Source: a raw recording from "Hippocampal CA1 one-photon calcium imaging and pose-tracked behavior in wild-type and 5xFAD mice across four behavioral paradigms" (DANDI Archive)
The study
A collection of head-mounted miniscope recordings from dorsal hippocampal CA1 of freely moving mice in open fields and a contextual fear task, made for asking how cells represent place, movement, objects and context across days, genotypes and treatments.

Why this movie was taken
One recording of many, not chosen for its content. Wild-type male H23, 7 months, day 4 of 4 in a 44 x 44 cm arena with four fixed objects; no drug is mentioned. GCaMP6s brightens as calcium rises in active neurons. Left: fluorescence. Right: local dF/F above each pixel's 30th percentile, diffuse background removed, black 0 to white +37%; field-wide changes show only on the left. One-photon, single view through a GRIN lens; 2.12 µm pixels; 7 raw frames averaged, about 0.35 s per frame. The 59.5 s clip starts 483 s into the session; motion-corrected by the authors, lossy compression. Behaviour is not visible. Scored: object 3 at 4.9-6.5 s, object 2 at 38.8-41.1 s; corner mainly 22.0-39.1 s; centre 40.0-59.5 s; fastest 46-50 s (about 9-11 cm/s); nine rearing bouts between 0 and 50.9 s.

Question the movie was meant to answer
Which cells in the field change in calcium signal, when, and does this relate to the mouse's position, speed, rearing or object visits?

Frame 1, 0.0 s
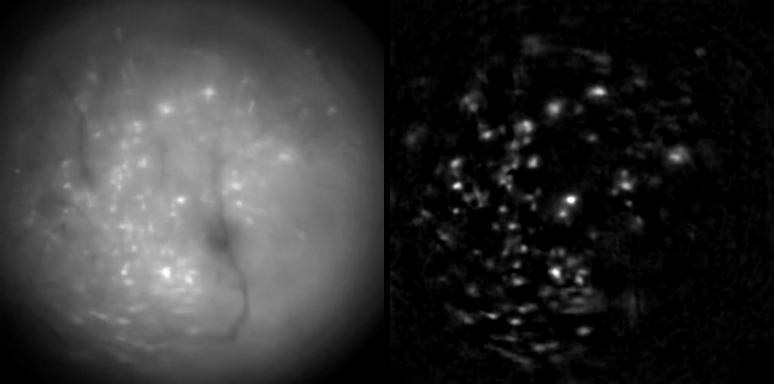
The field is dorsal CA1 of hippocampus, where GCaMP6s-expressing cells, probably mostly pyramidal neurons, lie beneath the lens as small bright somata. Blood vessels cross them as dark lines because haemoglobin absorbs light. When a CA1 pyramidal cell fires, especially in a burst, calcium enters through voltage-gated channels, and GCaMP6s reports it with a fast rise and a decay lasting a second or more, so each frame carries a trace of recent spikes. In other work, many of these cells fire in place fields, and some are modulated by speed or objects. This clip asks whether such links appear as a familiar mouse explores, rears and visits objects.

At this moment a scattered subset of cells has raised calcium. A soma near the main vessel, with a dimmer neighbour, and another in the dense cluster below it stand highest above their own baselines, while many others are modestly raised. Few cells stand out on the far side of the vessel, which could reflect weaker expression or focus rather than silence. The elongated streaks at the lower margin may be processes or lens distortion. One frame cannot show whether any signal is rising or decaying, and the first scored object visit is still 4.9 s away.

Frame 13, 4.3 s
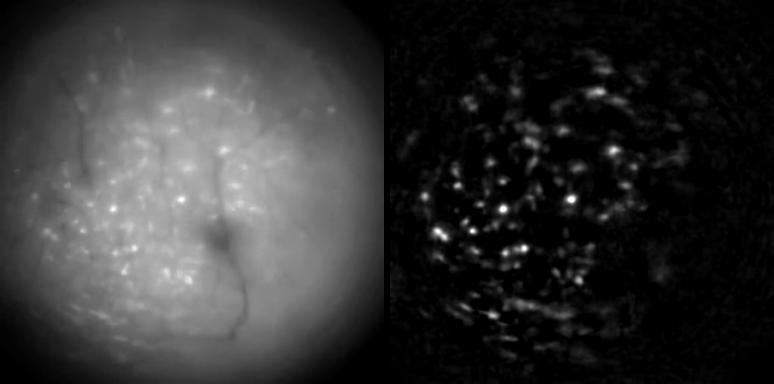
The active set of CA1 cells is turning over within seconds, as different neurons fire and fall quiet. The soma beside the main vessel stays high throughout, so it probably keeps firing, because a single GCaMP6s transient should have decayed noticeably by now. Its dimmer neighbour fades, while the bright soma in the dense cluster below declines gradually, losing about a third of its signal by 2.1 s and two thirds by 4.3 s. Nearby, one cell of a tight row lights at 0.7 s and its neighbours join by 1.4 s. The neighbours then dim slowly, the fast-rise, slow-decay shape expected of spike bursts, but the first cell dips and flares again at about 3 s, so it probably fired a second burst. One streak at the lower margin follows the simpler course, so it carries real calcium activity, whatever its shape.

By 3.5-4.3 s, new cells rise at the field's outer edge, in the middle of the dense region and beside the vessel's upper end. The mouse is scored in a corner from 0.8 s, and these onsets precede the object 3 visit and follow the rearing bout that ended at 1.9 s. They could reflect place or approach, but one pass cannot separate those from unrelated firing.

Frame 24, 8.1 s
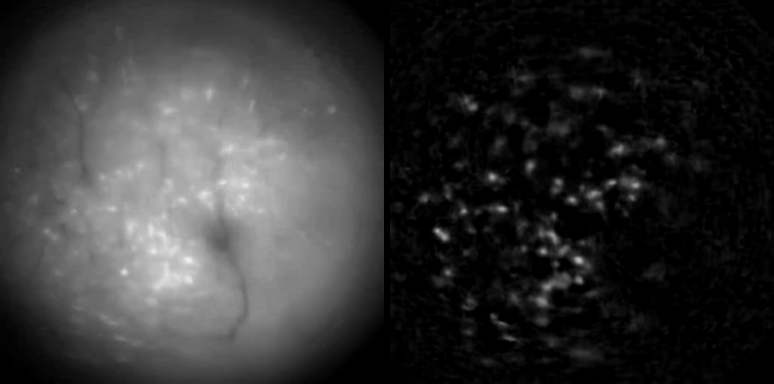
The soma beside the main vessel finally winds down, dimming steadily from 5.0 s as calcium is cleared faster than new spikes admit it. The tight row below it also fades. During the object 3 visit, the bright soma in the dense region dims, but an adjoining cell or process lights at 5.7 s, forming a short bar that stays high to 6.7 s and fades by 8.1 s. It is a candidate for object or place tuning, but one visit cannot show that.

After the visit, between 7.4 and 8.1 s, many cells in the dense cluster below rise nearly together, with a local glow probably from out-of-focus cells and neuropil. A burst of shared input might do this, as might cells that happen to share a preferred place. A group just across the upper vessel has brightened since about 6.4 s, so the far side's earlier quiet was partly true inactivity; farther out, expression or focus may still limit detection.

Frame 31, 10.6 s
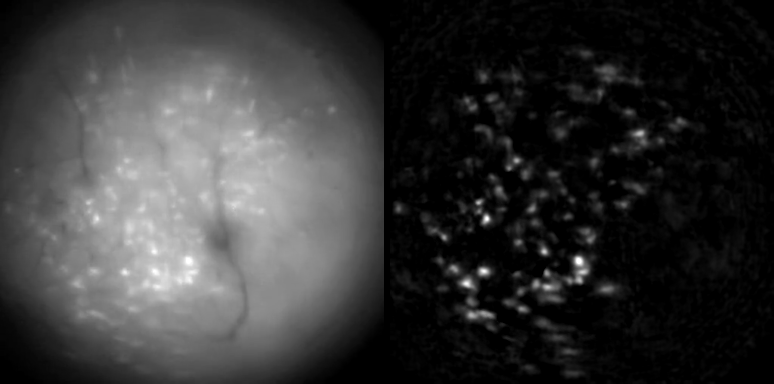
The active CA1 population keeps handing over, now in staggered groups. In the dense cluster, the joint rise seen at 8.1 s builds to about 8.9-9.2 s, and then its members part ways. The middle cells and their diffuse glow fade. On the side toward the main vessel, one soma peaks near 9.6-9.9 s, while another holds level until 9.9 s and then climbs afresh by 10.6 s, probably with a new burst, about when a rearing bout begins (10.4 s). That divergence weakens the idea of one brief shared burst, though shared input could have started it.

Meanwhile a small group near the lower end of the outer thin vessel lights from 8.5 s, is strongest around 9.6-10.3 s and then eases. A soma farther out fades after 8.5-8.9 s, and new cells on the outer side of the dense cluster rise from 9.9-10.3 s. Staggered onsets would fit a mouse moving through successive place fields: it is scored by the wall from 8.1 s, with no object visit, but its exact path is not visible. In other work place cells imaged at high resolution showed no shared tuning among near neighbours, and earlier reports of clusters may include signal bleed-through (PMC12933062), so these clusters may be partly chance or optical blending.

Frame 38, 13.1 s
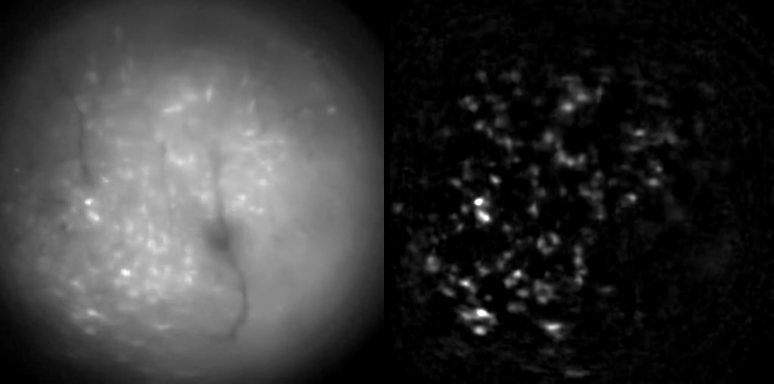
The CA1 population hands over again, with some cells finishing while others start. The somata on the main-vessel side of the dense cluster peak by about 11.0 s and sink to less than half by 13.1 s, so their firing has probably slowed or stopped. A bright soma on the cluster's outer side holds until about 12.4 s before easing.

Higher up, one soma jumps at 11.0 s, peaks at 11.3 s and loses half its signal in about two seconds, as expected of a brief spike burst. A patch of cells just outside the main vessel's upper end rises alongside it but fades slightly more slowly. Near the lower end of the outer thin vessel, one member of the group active earlier dims by 11.3 s, climbs again at 11.7 s and more steeply at 12.8 s, when a neighbour joins it; by 13.1 s they are the brightest pair, suggesting renewed firing. Streaked sources at the lower edge also brighten, first by 12.0 s and then at 12.8-13.1 s.

No object visit is scored here, so objects need not drive this turnover. The 11.0 s onsets fall inside a rearing bout (10.4-11.3 s), and the pair's rise falls in a spell of faster walking along the wall (about 8 cm/s at 12-14 s), so rearing, speed and place are candidates, as is internally generated firing; single coincidences do not separate them.

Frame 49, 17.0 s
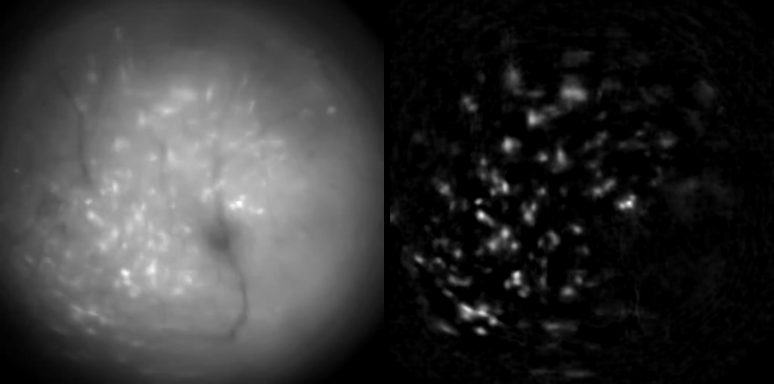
The CA1 population keeps changing its active members, now with new groups on different schedules. A soma in the dense cluster brightens with its neighbours from 13.5 s, is strongest around 14.2-15.2 s and has lost about a third of its signal by 17.0 s, as expected when a burst ends and calcium is cleared. The streaked sources at the lower margin are just as strong from 14.2 to 16 s before they weaken, so they are among the most active here. On the far side of the main vessel, an adjoining pair climbs sharply by 14.2 s but is still high at 17.0 s, so it probably keeps firing. A broader patch across the vessel rises with this pair, then weakens.

Meanwhile the pair near the outer thin vessel, briefly joined by a third cell at 13.8 s, declines slowly. Cells just inward of it rise by 15.6-16.3 s, and a patch in the middle of the dense region lights at 17.0 s.

The broad upper patches at 17.0 s may be activity, but nearby cells also look softer, so a small focus or position shift could contribute, and a rearing bout begins just then (16.7 s). The mouse moves from the wall into a corner at 14.9 s, after the dense-cluster soma and far pair have switched on, so corner entry did not start them; other aspects of place remain possible.

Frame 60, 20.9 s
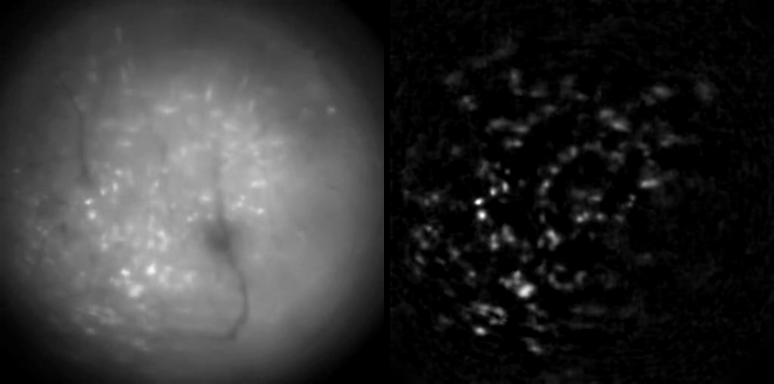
The CA1 population passes activity to cells near the outer thin vessel while one strong source persists in the dense cluster. That soma climbs from 18.4 s, peaks by 19.1 s and is only slightly dimmer at 20.9 s, so it probably keeps firing. Near the lower end of the thin vessel, two neighbouring somata peak around 19.1-19.5 s and fade, then a cell just below them brightens by 19.8 s and another beneath it by 20.9 s. Both of these fired earlier as the thin-vessel pair, so this is renewed activity. Meanwhile the pair across the main vessel sinks from 17.4 s, as expected once firing slows and calcium is cleared.

The broad upper patches fade while the main vessel's upper stretch sharpens, strengthening the suspicion of a focus or tissue shift around 17 s. The faint arc of raised spots around that vessel by 19.5-20.2 s may share this cause, so it is weak evidence for coordinated firing.

The thin-vessel sequence follows the rearing bout that ended at 18.1 s and runs while the mouse moves slowly along the wall (18.4-22.0 s), with no scored object visit, so successive positions or internal sequences are likelier drivers than rearing.

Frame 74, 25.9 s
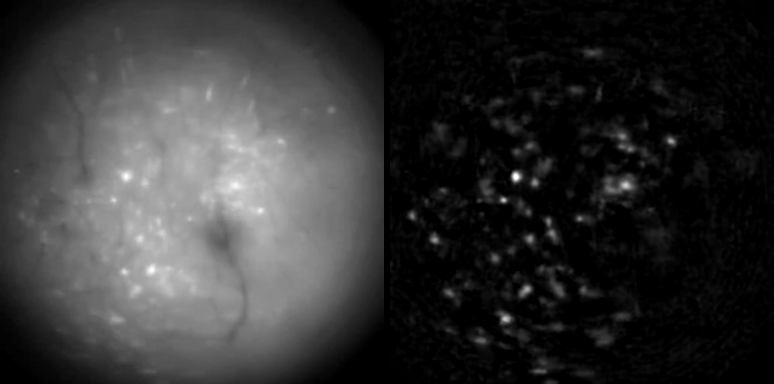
The CA1 population hands activity on again as the mouse enters its main corner stay at 22.0 s, but through staggered onsets rather than one switch. A row of cells at the outer edge is already rising by 21.6 s, peaks around 22-22.7 s and fades. The pair near the outer thin vessel declines by 24.1 s, while a cell just inward rises from 22.3 s, stays high through 24.8 s and eases. Another above it lights at 23.7 s, dips near 25 s and climbs again to be brightest at 25.9 s, so it is probably still firing. The persistent dense-cluster soma finally dims by 23.4 s, but a source at the cluster's lower side stays raised from 21.6 s.

Across the main vessel, a soma and its surrounding glow climb from 24.4 s, and a more distant cell lights at 24.8 s. These two onsets fall within or just after a rearing bout (23.9-24.7 s), whereas the soma near the thin vessel starts just before it. The main vessel's upper stretch and lower branch blur meanwhile, so a focus shift may add to that glow, though less easily to the compact somata. Corner or rearing tuning is possible, but needs repeated visits.

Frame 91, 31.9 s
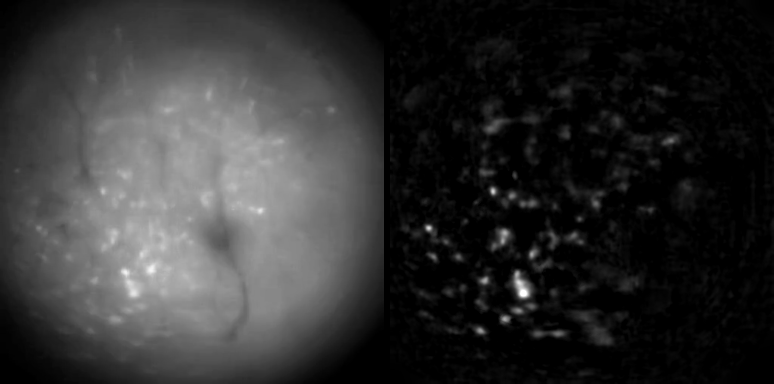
The CA1 population replaces its leading cells although the mouse is scored mainly in the corner, so corner occupancy alone does not hold one set active. The compact soma near the outer thin vessel peaks at 26.6 s and then fades without a plateau, almost to baseline by 31.9 s, as expected once firing slows. In the dense cluster, a tight group lights between 28.0 and 29.1 s: its upper soma leads, then the lower neighbour overtakes it by 29.8 s and remains strongest, so it probably keeps firing. Another soma, by the thin vessel's lower end, fires briefly near 27.6 s and again more strongly around 30.5-30.8 s before easing. These onsets precede the next rearing bout (31.0-31.6 s), so rearing did not trigger them; small movements or internal sequences could.

Across the main vessel, the soma and glow peak near 26.2 s and fade by 29.1 s as the vessel's upper stretch sharpens, so a focus shift probably contributed to that glow. It may also add to the many small outer spots at 29.1-30.8 s. The broad wedge beside the lower vessel, clear from 26.9 s, strongest near 28 s and weakening by 30.8 s, is too large for one soma; neuropil or tissue shift could explain it.

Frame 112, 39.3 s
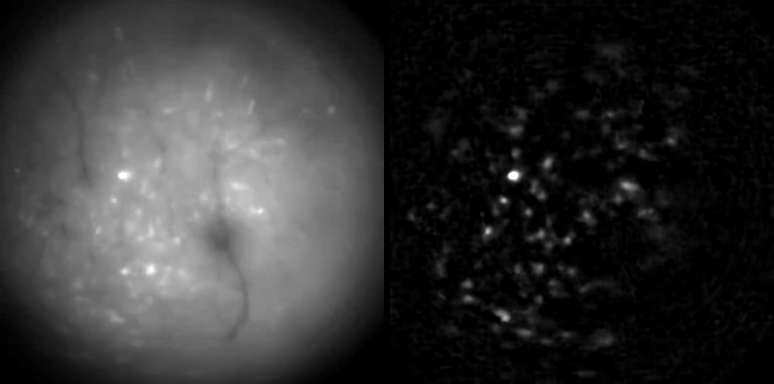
One CA1 neuron, just inward of the outer thin vessel's lower end, now dominates the population. It lights at 32.6-33.3 s, brightens by 34.4 s and is still high at 39.3 s, longer than one GCaMP6s transient should last, so it probably keeps firing. Its centre lies only about 6 µm from the compact soma that has just faded, so it is probably an overlapping neighbour, though the same cell firing again cannot be excluded. Corner occupancy alone does not explain it, since it switches on some 11 s into the stay; nor can object 2 contact at 38.8 s have triggered it. It does start inside a rearing bout (32.2-34.0 s), but outlasts it by more than 5 s, so rearing could trigger it but not sustain it. A smaller soma below, active around 23-25 s too, rises in the same bout and again at 37.2-37.6 s, within another (36.7-38.6 s).

Meanwhile the tight dense-cluster group sinks gradually to near baseline by 39.3 s. A row of cells above it builds from 35.4 s, peaks near 36.1-36.8 s and fades, a briefer episode.

Across the main vessel, a source rises from 37.6 s and is bright by 39.0 s. It began before object 2 contact, and the same soma was active at 24.4-28 s with no object visit, so object tuning is a weak explanation; the vessel's upper stretch also blurs again.

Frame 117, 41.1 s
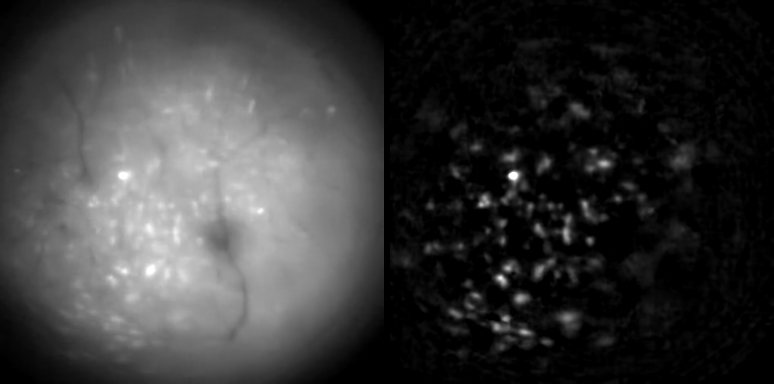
CA1 recruits many cells within about a second during the object 2 visit and the move toward the centre, while the dominant neuron near the outer thin vessel stays high throughout. Just below and outward of it, a small group lights at 39.7 s, peaks around 40.0-40.4 s and fades. A pair in the dense cluster rises with this group and declines more slowly, and streaked sources at the lower margin strengthen too. Elongated sources near the main vessel follow, clearest at 40.7-41.1 s, so recruitment is staggered rather than one synchronous burst.

The object visit, the exit from the corner at 39.1 s, the centre entry at 40.0 s and faster movement overlap, so none can be singled out as the driver. The rearing bout from 40.6 s comes after the first wave, so it cannot have started it. The raw background also brightens by about 13%, as much on the cell-poor side across the main vessel as over the active cells. It is therefore field-wide, from out-of-focus neuropil, blood volume or focus, and the vessel's branch sharpens meanwhile.

The source across the main vessel dims before the visit ends, which further weakens its case for object tuning. Another beside the vessel's upper end rises instead.

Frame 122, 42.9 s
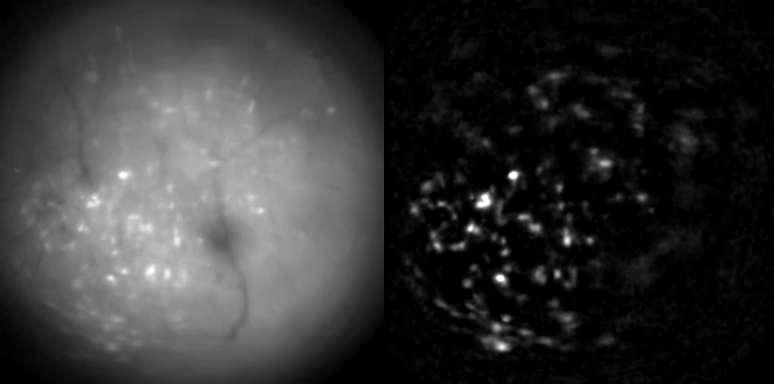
As the mouse leaves object 2 and stays in the centre, CA1 activity regroups rather than quietening: at least as many sources are raised at 42.9 s as during the visit, and the strongest are brighter. The small group below and outward of the dominant neuron, which flared and faded during the visit, rises again from 42.2 s and is much brighter by 42.5-42.9 s. This looks like renewed firing, and because it follows contact, touching the object cannot be its only driver. The dominant neuron remains high but shrinks slightly by 42.9 s, perhaps as its firing slows. In the dense cluster, the lower soma of the pair dips and recovers by 42.5 s, while a soma just below it fades by 42.2 s. A broad glow toward the lower vessel peaks at 41.5 s and subsides.

Many outer spots, a marginal arc and a curved strand below the dominant neuron emerge together as outer tissue sharpens and the raw background dims. Some of this may be a focus or tissue shift, although the compact group's strong rise is harder to explain that way. The mouse is now moving slowly (about 2 cm/s) and the rearing bout ended at 41.3 s, so place or heading is a likelier driver than speed or rearing.

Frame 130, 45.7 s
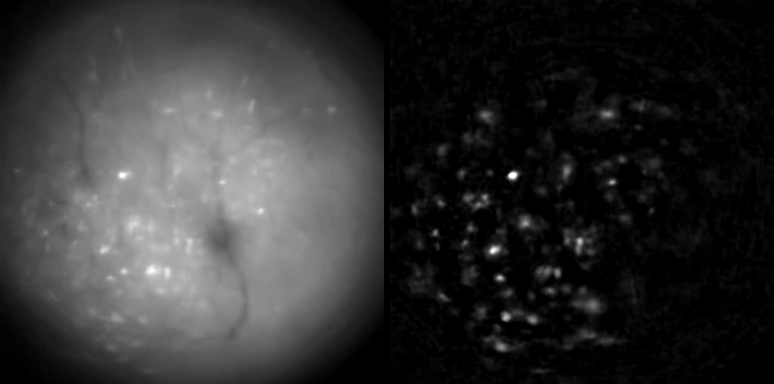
The dominant CA1 neuron stays active while its neighbours trade places. It has been high since about 34 s, through the corner stay, the object 2 visit and now the centre, so tuning to one of those alone cannot explain it. Its centre is held near the display ceiling, but the soma has kept shrinking since about 40 s, so its calcium is probably declining slowly as firing eases.

The compact group below it drops steeply between 43.2 and 43.9 s, then sinks to weak separate spots, as expected when renewed firing stops. The lower dense-cluster soma fades more slowly. A soma just above it is faint at 44.6 s but strong by 45.3 s, a rapid onset consistent with a spike burst. This precedes the fastest running at 46-50 s, so peak speed is not its trigger; place or acceleration could be.

A diffuse patch at the outer edge peaks around 44.3 s and fades, probably from neuropil or out-of-focus cells. The curved strand and marginal arc fade together, and the main vessel's branch is blurred by 45.7 s, strengthening the case for a focus or tissue shift.

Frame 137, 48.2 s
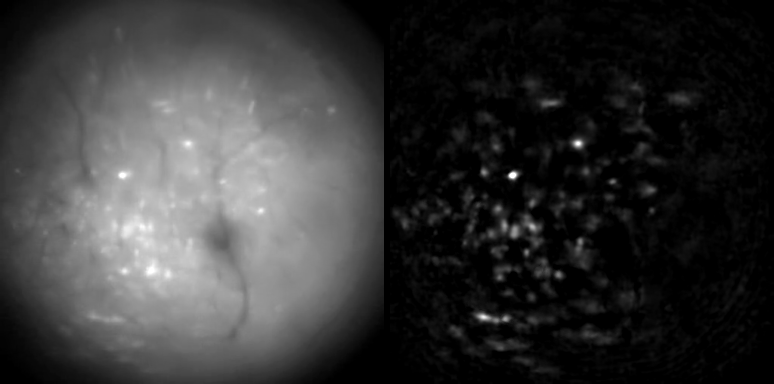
CA1 hands activity to new cells as the mouse enters its fastest running, while the dominant neuron stays active some 15 s after onset, though still shrinking slowly. A compact soma between the short middle vessel and the main vessel's upper stretch is silent at 45.7 s, appears at 46.1 s as the running period starts, and climbs through 48.2 s, so calcium is probably entering over repeated spikes rather than one burst. Its onset makes it a candidate for speed or place tuning, though one run cannot separate them.

The dense-cluster soma that flared at 45.3 s fades from 46.1 s and is almost lost by 48.2 s, so it does not track sustained speed. A patch below the outer thin vessel's end peaks near 46.4 s, then subsides. Mid-cluster cells brighten by 47.5 s and more join at 48.2 s, alongside a lower-margin streak. The raw background also brightens, on the cell-poor side as well as over the cells, and the main vessel's upper branch sharpens, so shared neuropil activity, blood volume or a focus shift may inflate this broad recruitment.

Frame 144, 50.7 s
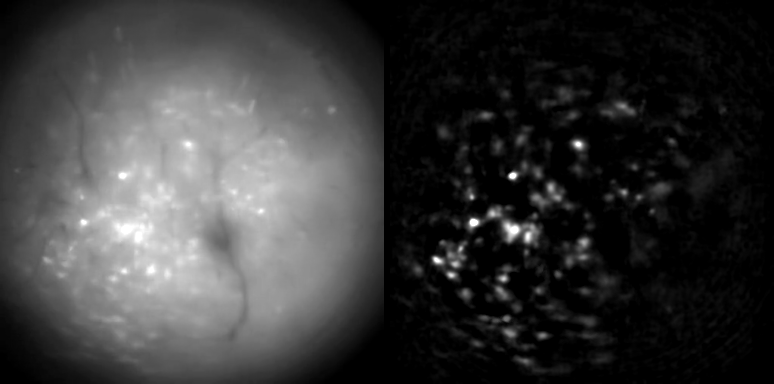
CA1 activity builds in a mid-cluster core and an outer group as the fastest running ends. The mid-cluster cells already rising at 48.2 s climb between 48.9 and 49.6 s, and by 50.0 s two adjoining somata dominate, so these cells probably fire repeatedly. A compact outer soma climbs at 49.2-49.6 s with one at the field's edge, just before or as a rearing bout starts (49.5-50.9 s). More edge cells join at 50.0-50.3 s, within the bout, a staggered recruitment that would fit rearing or successive place fields. A soma above the core peaks only briefly at 48.5 s, at the site of the short bar that lit during the object 3 visit. If it is the same source, firing here with no object nearby weakens object tuning. The lower-margin streak fades.

The running-period soma levels off at about 48.9 s and is only slightly lower at 50.7 s, just past the fastest bout; slow GCaMP6s decay could explain that, so speed tuning remains open. The dominant neuron persists with little further change.

A curved strand joins the outer soma to the core from 50.0 s, and a diffuse patch toward the main vessel rises by 50.7 s. The raw background brightens, so neuropil or a focus shift may contribute to these, less so to the compact somata.

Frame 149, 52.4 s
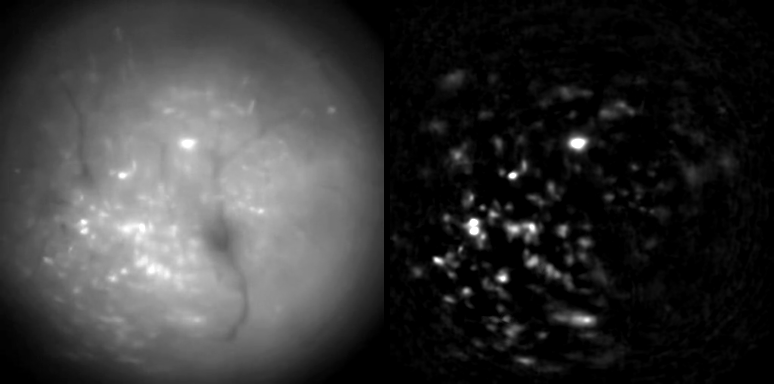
CA1 activity shifts from the mid-cluster core to a few strong cells after the fastest running and the last scored rearing bout have ended. The running-period soma dips at 51.0 s, then climbs from 51.4 to 52.4 s, well above its level during the run, while the mouse moves at only about 2 cm/s. Fresh calcium entry is the likely cause, so the slow-decay explanation offered at 50.7 s cannot cover this phase, and high speed cannot be its only driver; place in the centre or heading remain possible.

Beside the bright outer soma, a partner just below it appears by 51.7 s and matches it by 52.1 s, a rapid onset consistent with a burst. The core and most edge cells fade, although one core member rebounds at 52.4 s. A lower-cluster soma and a band extending from it light by 51.4 s, and a lower-margin streak strengthens.

The dominant neuron persists at the reduced level it reached during the run, so its firing is probably lower than at its peak but has not stopped. The raw background dims, while the diffuse patch and curved strand subside, as shared neuropil or a focus shift would explain.

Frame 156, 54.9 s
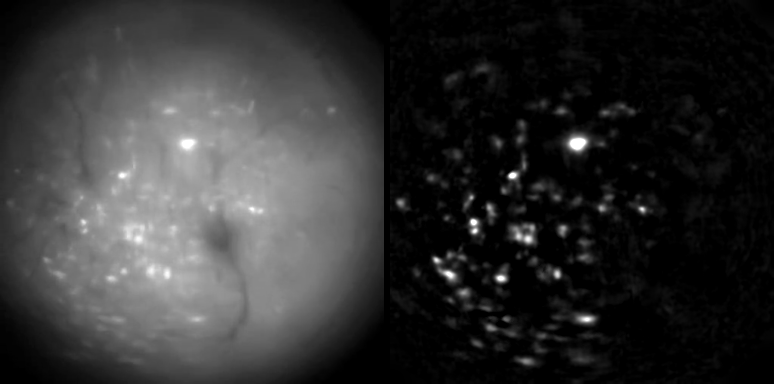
CA1 keeps replacing its active cells although the mouse stays in the centre, with no object visit or rearing bout scored, so neither event is needed for turnover. The running-period soma enlarges slightly by 53.9 s and stays at the display ceiling to 54.9 s. Sustained firing is likely, and persistence well past the fastest bout further weakens speed as its sole driver.

The outer pair shrinks gradually from 53.1 s, as expected when firing slows and calcium is cleared. Below it, an outer-edge soma brightens by 53.9 s and peaks around 54.2-54.6 s. In the mid-cluster core, a lower member gains as the upper bar fades. The lower-cluster soma dips, then rebounds by 54.9 s, while a neighbour toward the main vessel lights, suggesting renewed and new firing.

Across the main vessel, a compact cell stands out by 53.9 s and then eases, but surrounding vessels blur, so focus may contribute. The dominant neuron persists without further clear weakening.

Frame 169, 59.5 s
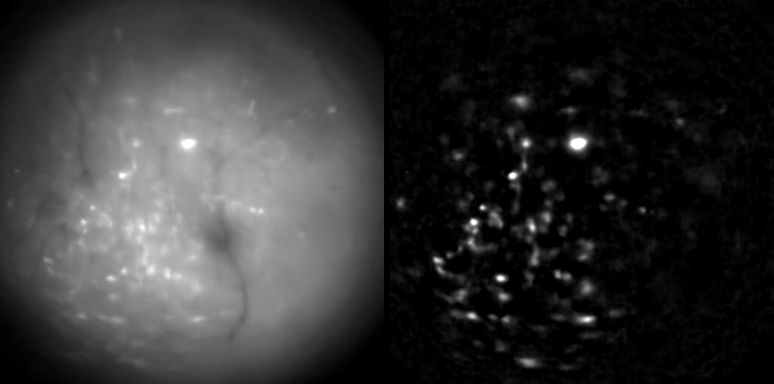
CA1 ends the clip with a small persistent set of sources while their neighbours keep changing. The running-period soma stays at the display ceiling throughout and its unsaturated rim is steady too, so sustained firing is likely. The dominant neuron also persists, some 26 s after onset and across corner, object and centre periods, which no single scored event explains. They are not alone: the upper member of the outer pair, the lower-cluster soma and a lower-margin streak also stay high, so prolonged activity is not special to those two cells.

Below the outer pair, the outer-edge soma gives way by 55.6 s to a curved band that slowly dims, perhaps a process or blended cells. The core and lower-cluster neighbour fade by 57.4 s. One core cell then rises to a peak at 58.8 s, as cells inward of the outer pair brighten from 58.1 s. A compact soma above the dominant neuron appears at 58.8 s and strengthens by 59.5 s, suggesting fresh firing.

The raw background brightens and vessels sharpen late, so neuropil or focus may inflate the broader recruitment. Turnover within one centre stay, at about 2 cm/s and with no rearing, fits finer position or internal sequences, but establishing tuning needs tracked position and repeated visits.

